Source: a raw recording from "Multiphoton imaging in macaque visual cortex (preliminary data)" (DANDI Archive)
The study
Visual cortex (areas V1/V2) of living pig-tailed macaques was labelled with a calcium indicator by a viral vector and imaged with two- or three-photon microscopy at several depths while gratings of varied direction and spatial frequency were shown, to measure visual responses.

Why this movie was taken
It is one of several such recordings, not chosen for what it shows, so it may be uneventful. Male macaque 131, 4 years old; one plane 600 µm deep, three-photon (1300 nm). The single grey panel is GCaMP6s fluorescence (AAV(PHP.eB)-Syn-GCaMP6s), brighter as calcium rises in active cells and their processes; fine flickering grain is noise. A grating is shown for 2 s about every 3.8 s throughout (12 directions, 5 spatial frequencies), but the onset and identity of each are not known for these frames. The clip is a 0 to 59 s excerpt (201 frames) of a longer recording, about 0.3 s per frame; the clock is estimated from the stimulus rhythm. Each frame averages 2 raw frames, with light smoothing and a running mean over 3 movie frames, which blurs fast changes. Motion-corrected by the authors; fixed contrast, gamma 0.8. Scale unknown; the scan was resampled to a square, and the view may be rotated or mirrored.

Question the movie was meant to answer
Does the fluorescence of cells and processes in this plane change while gratings are being shown, and if so where and when?

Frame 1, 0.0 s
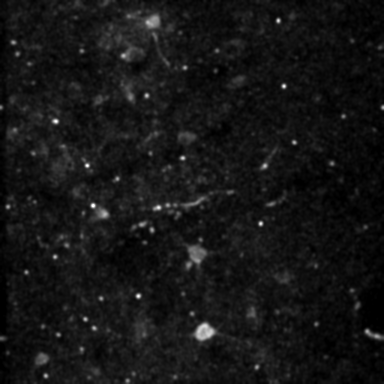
Neurons of macaque visual cortex lie in this plane, about 600 µm down and probably within layer 3 or upper layer 4. Only some express GCaMP6s strongly enough to stand out from the dim surrounding neuropil. In V1 and V2, many neurons fire preferentially to particular grating orientations, directions and spatial frequencies. Spikes open voltage-gated calcium channels, and calcium binding to GCaMP6s raises its fluorescence within a few hundred milliseconds, followed by decay over a second or more. Repeated gratings therefore test which cells and processes are driven, though each should respond to only some stimuli.

At this moment a few somata are clearly labelled. The brightest has a ring of cytoplasm around a darker nucleus, as expected when the indicator is excluded from the nucleus, and a thin process leaves it. A dimmer, angular neuron above it shows the stubs of its dendrites. Between cells, a long process runs in the plane, smooth in one stretch and beaded in another, so it could be a dendrite or a varicose axon. The scattered bright dots are probably neurites crossing the plane, although some may be autofluorescent lipofuscin. The dark gaps may be blood vessels. Brightness here mixes expression with calcium, so one frame cannot show who is active.

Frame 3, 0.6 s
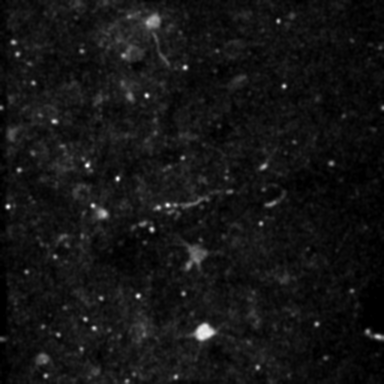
No neuron can yet be said to have responded; the tissue has more likely moved a few micrometres in depth, as living cortex does with heartbeat and breathing. Several unrelated cells change together, and in opposite directions. The angular neuron's soma dims and loses its rounded outline while its dendrite stubs become clearer, which fits optical sectioning through a slightly different level of the same cell. An oval soma above the long process fades almost completely within 0.3 s, too fast for GCaMP6s decay alone, while a faint ring-shaped cell to one side and more of a curved neurite come into view.

The brightest neuron loses its dark nuclear centre and looks more uniformly filled, with fine processes visible on both sides. A calcium rise could contribute, but a section passing above or below the nucleus would look the same. The long process keeps its course, while brightness shifts between its beads.

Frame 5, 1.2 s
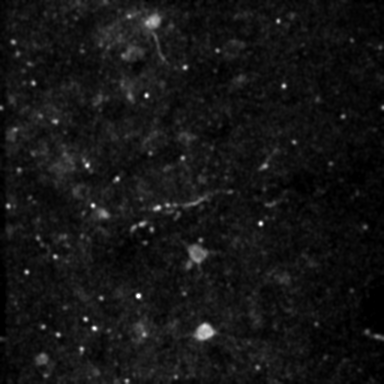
The cortex has probably shifted in depth again, at least partly back toward its starting level, and still no neuron shows a calcium response that can be separated from this movement. The plane holds nearly steady until 0.9 s, then several unrelated structures change together by 1.2 s. The angular neuron regains a rounded soma with a brighter cytoplasmic rim around a dimmer nucleus, while its dendrite stubs become less distinct. The brightest neuron dims slightly and shows a faintly darker centre again, which favours sectioning over a calcium rise as the reason it looked filled earlier.

The curved neurite and the faint ring-shaped cell fade in the same step, while a short arc of beads beside the long process brightens. A grating-driven response could be hidden in this mix, but would not by itself redraw cell outlines. The oval soma above the long process is returning too, though still a little fainter than at the start, so the plane is close to its first level.

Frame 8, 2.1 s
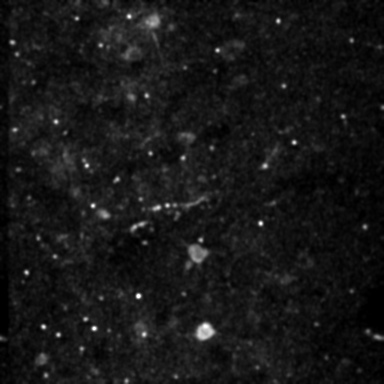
The cortex appears to keep drifting slowly through the focal plane, and no neuron yet shows a calcium response separable from that movement. The redrawing is mostly done by 1.8 s, then nearly stops. A third labelled neuron, far from the angular and brightest ones, loses most of the thin process leaving its soma, and the far end of the long process also fades. Meanwhile two dim somata, one of them faintly ring-shaped, become clearer, and the beaded arc beside the long process merges into a smoother curve. Bright points across the tissue likewise trade places, some appearing as others fade, as expected when neurites move in and out of focus.

The brightest neuron regains a cytoplasmic rim around a darker nucleus, as at the start, supporting sectioning as the reason it had looked filled. The angular neuron hardly changes, so it gives no sign of being driven by a grating. A weak decay of calcium in the fading process cannot be excluded.

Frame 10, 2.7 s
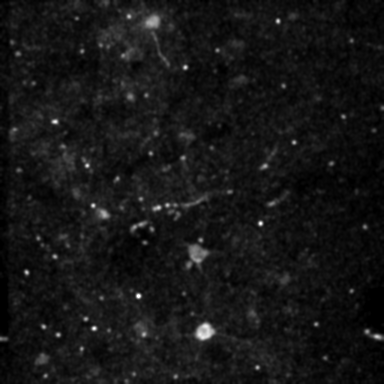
The cortex seems to reverse its drift, bringing back a level of tissue seen earlier, and no neuron shows a separable calcium response. From 2.4 to 2.7 s the third neuron recovers the thin process leaving its soma, now longer and kinked, and the long process regains a bead at its far end. The curved neurite lengthens, and the angular neuron's dendrite stubs sharpen. The two dim somata that had just come into view fade in the same interval. This argues that the earlier loss of the third neuron's process was defocus rather than calcium decay.

The section at 2.7 s is close to the one at 0.0 s, so the tissue has gone out and back in a little under 3 s, which would suit breathing, though this is a guess from one cycle. The brightest neuron fits this: its rim and darker nucleus are visible again, as they were at the start. Its filled look at 0.6 s belonged to a different level, so it needs no calcium rise to explain it.

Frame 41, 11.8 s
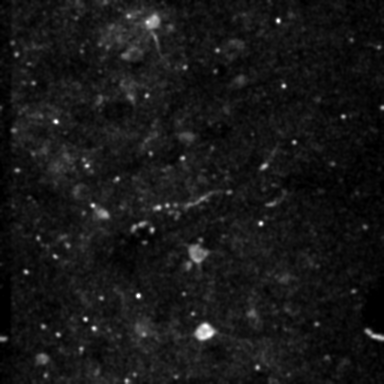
The cortex keeps moving through the focal plane in a regular rhythm, and no neuron shows a calcium response that stands clear of it. Between 9.1 and 10.0 s the angular neuron shows its dendrite stubs. By 10.6–10.9 s the plane cuts its soma as a cytoplasmic ring around the nucleus, and by 11.8 s the stubs begin to return. The far end of the long process fades and reappears with it. Successive cycles take about 2.9 s, which supports breathing as the source and is shorter than the 3.8 s grating rhythm.

The brightest neuron is somewhat brighter than in the first 3 s, by about a sixth when sections with a ring-shaped angular neuron are compared. Its soma looks filled at 10.6–10.9 s, but a faintly darker nucleus is visible again by 11.5–11.8 s. The angular neuron and the surrounding neuropil have brightened as well, so a cause shared across the tissue, either wider excursions or a modest rise in network activity, explains this better than firing of this one cell.

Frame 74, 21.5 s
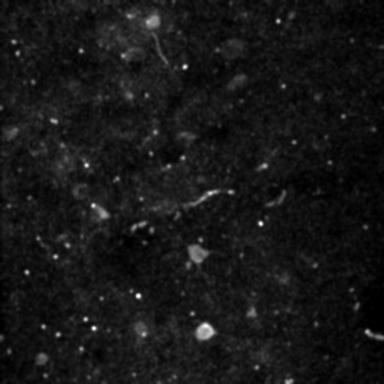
The long process has undergone the clearest lasting change so far, and the change is confined to that neurite. Its near-end beads were distinct until about 13.5 s. They brightened and smeared into a diffuse glow at 14–16 s, then faded over the next few seconds to roughly a third of their earlier signal by 21.5 s. Its far half, barely visible before 12 s, brightened several-fold between about 16 and 20 s and is still bright. The arc of beads beside it and the angular neuron keep their usual sections, so a general shift in depth does not explain it. Calcium falling in the varicosities while rising farther along is one possibility; a local displacement or change in shape of the neurite is another.

The brightest neuron dims between 20.4 and 21.5 s, but the third neuron and the neuropil dim at nearly the same time, and the brightest neuron had also dipped when the angular neuron was star-shaped near 18.3 s. The cause is therefore probably shared, through depth, collected light or network activity, and cannot be assigned to calcium clearance in this cell. A dim oval soma, one of a pair not far from the third neuron, peaks near 14.5 s at about one and a half times its level in neighbouring cycles, a weak candidate for a brief calcium rise.

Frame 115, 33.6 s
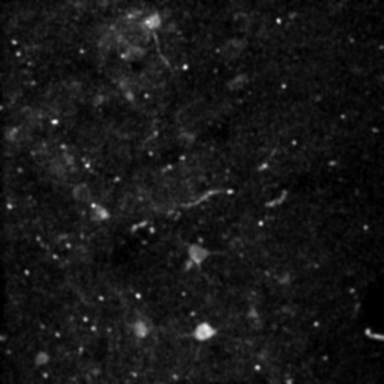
The dim soma beside the brightest neuron has switched to a brighter state, the strongest candidate so far for a calcium rise. At 23.9 s it was still faint, then brightened over about a second from 24.2 to 25.1 s, reaching roughly twice its previous level when sections with a ring-shaped angular neuron are compared. It stays raised to 33.6 s. Movement still modulates it, so it dims whenever the angular neuron turns star-shaped, but even then it is nearly three times brighter than it had been in that section. The other labelled cells make no matching lasting step, which argues against a change of depth. Sustained firing could hold calcium high in this way; impaired calcium handling in the cell is the main alternative. The rise outlasts several 3.8 s grating cycles, so it does not look like a response to one stimulus.

The tissue movement has meanwhile become smaller on one side. The angular neuron keeps its dendrite stubs at almost every phase from 30 s and seldom reaches its full nuclear ring. The brightest neuron fluctuates but remains strongly fluorescent, so its earlier dimming did not last. The long process keeps its faint near end and bright far half.

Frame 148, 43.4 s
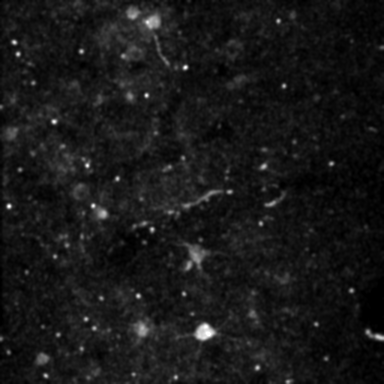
A neuron next to the third neuron has raised its fluorescence to a lasting higher level, a second candidate for a sustained calcium rise. Only a faint smear lay there at 33.6 s. It began to brighten at about 38 s and more than doubled by 41 s, in two steps, becoming a round, filled soma. The rise continued through star and ring sections of the angular neuron, and the soma is visible at every phase up to 43.4 s, while its labelled neighbour barely changed. Movement in depth therefore does not account for it. Firing would make a dim GCaMP6s-expressing cell stand out this way, but a climb of about 3 s, held for longer than a grating, is not what a single 2 s stimulus would be expected to give.

The angular neuron again passes from star to full nuclear ring and back in about 3 s. The soma beside the brightest neuron brightens with the ring and dims with the star, but at both phases it stays well above its level before 24 s, so its raised state persists. The brightest neuron stays strongly fluorescent throughout.

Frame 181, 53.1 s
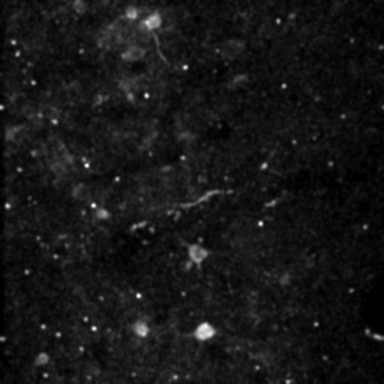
Most labelled neurons are in the same state as ten seconds earlier, and what varies is still mainly the depth at which the cortex is cut. The angular neuron is a nuclear ring at 50.7–51.3 s, a star with dendrites by 52.2–52.8 s, and is turning ring-like again at 53.1 s. The soma beside the brightest neuron brightens with the ring and fades with the star, while the curved neurite does the reverse. This cycle of just under 3 s is shorter than the 3.8 s grating rhythm, so breathing explains it better than visual drive.

The neuron next to the third neuron keeps its raised fluorescence. Around 51.0 s its soma looks weaker and a bright point, probably a neurite passing beside it, comes into view with the ring-shaped section, but the cell still exceeds its level before 38 s at both phases. The soma beside the brightest neuron is likewise still raised. Such lasting elevation in two separate cells suggests sustained firing or altered calcium handling rather than responses to particular gratings. The brightest neuron stays strongly fluorescent at every phase, which fits strong expression or sustained firing.

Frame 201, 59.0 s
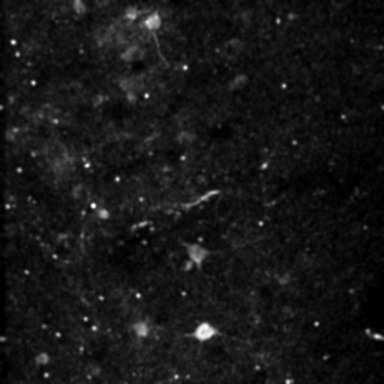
A large oval soma not far from the third neuron has produced the clearest brief calcium transient of the excerpt. It was barely visible at 53.7 s, brightened from 54.0 s to a peak at 55.5 s, when its cytoplasm stood out as a ring around a dark nucleus nearly five times above its earlier contrast, and had lost about half of that rise by 56.0–56.3 s. It was almost back to baseline by 58.7–59.0 s. Spikes opening calcium channels, followed by calcium clearance and slow release from GCaMP6s, would give this rise and fall. Movement would not: the angular neuron passes from ring to star and back to a ring by 57.2 s, while the oval soma rises and falls once, and earlier cycles through those sections brought no such signal.

A smaller oval soma nearby, the brightest neuron and the angular neuron also brightened at about 55 s, and the neuropil by roughly 15%, which could be wider network activity or a small shared optical change. The transient is short enough to be a response to one grating, and its rarity would fit a selective neuron, but without stimulus times spontaneous firing is equally possible.

The two persistently raised somata remain raised. The angular neuron is a star again by 59.0 s, and the brightest neuron still shows a clear rim and processes on both sides.

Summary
GCaMP6s-labelled neurons in macaque visual cortex report spiking as a rise in fluorescence within a few hundred milliseconds, decaying over a second or more. Here the main repeating change was mechanical: the cortex rocked through the focal plane about every 2.9 s from start to end, probably with breathing. The angular neuron alternated between a star with dendrites and a ring around its nucleus, and other processes came and went with it.

Four changes stand apart from that movement when matching sections are compared. Between 14 and 20 s the long process lost its near-end beads while its far half brightened. At 24.2–25.1 s the dim soma beside the brightest neuron roughly doubled in fluorescence and stayed raised to 59 s. At about 38–41 s a neuron next to the third neuron more than doubled and also stayed raised. At 54.0–58 s a large oval soma rose to nearly five times its earlier contrast, peaking at 55.5 s, and fell back. The brightest neuron fluctuated but stayed strongly fluorescent; its dimming near 21 s was shared by the third neuron and the neuropil.

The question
Yes, fluorescence changes in particular cells and in one process while gratings are being shown, beyond the movement, but none of the changes can be assigned to a grating. The best candidate for a stimulus response is the oval soma at 54.0–58 s. It rises and falls within about one 3.8 s grating cycle, shows a cytoplasmic ring throughout, and has no counterpart in earlier cycles through the same depth. A smaller oval soma near it and the neuropil brighten modestly at the same time. The two lasting rises (near 24 s beside the brightest neuron, and at 38–41 s next to the third neuron) outlast many gratings, so they do not look like responses to single stimuli. The curved neurite, the angular neuron and the triangular soma change mainly with depth. Unknown grating onsets prevent a test of tuning.

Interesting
1. The oval soma fires, by this reading, only once strongly in about 15 grating presentations. That would suit a neuron selective for one direction and spatial frequency, or spontaneous activity. I am fairly confident of the transient, not of its trigger. Aligning the stimulus log, and finding whether the cell responds again to the same grating in the full recording, would decide.

2. Two small somata switch, at different times, to a brighter state that lasts. Sustained firing or slow loss of calcium control could do this. I am confident of the steps, because both persist at each phase of the movement while most neighbours do not change, but not of the cause. A calcium-independent second label and a longer record would separate recovery from damage.

3. The long process lost its near-end beads by about 20 s, after they briefly brightened and smeared, while its far half brightened. The change is confined to this neurite, so a general tilt in depth is unlikely. Elsewhere, swellings along injured dendrites hold persistently high calcium [PMC12502544], so falling calcium in such swellings is possible, as is a local change in shape or position; confidence in either is low. Volumetric imaging and tracing the process to its soma would show what it is and whether the beads remain.

4. The tissue movement is regular, about 20 cycles per minute. I am fairly confident of the rhythm, and breathing is the likely source. Recording respiration alongside imaging would test this.

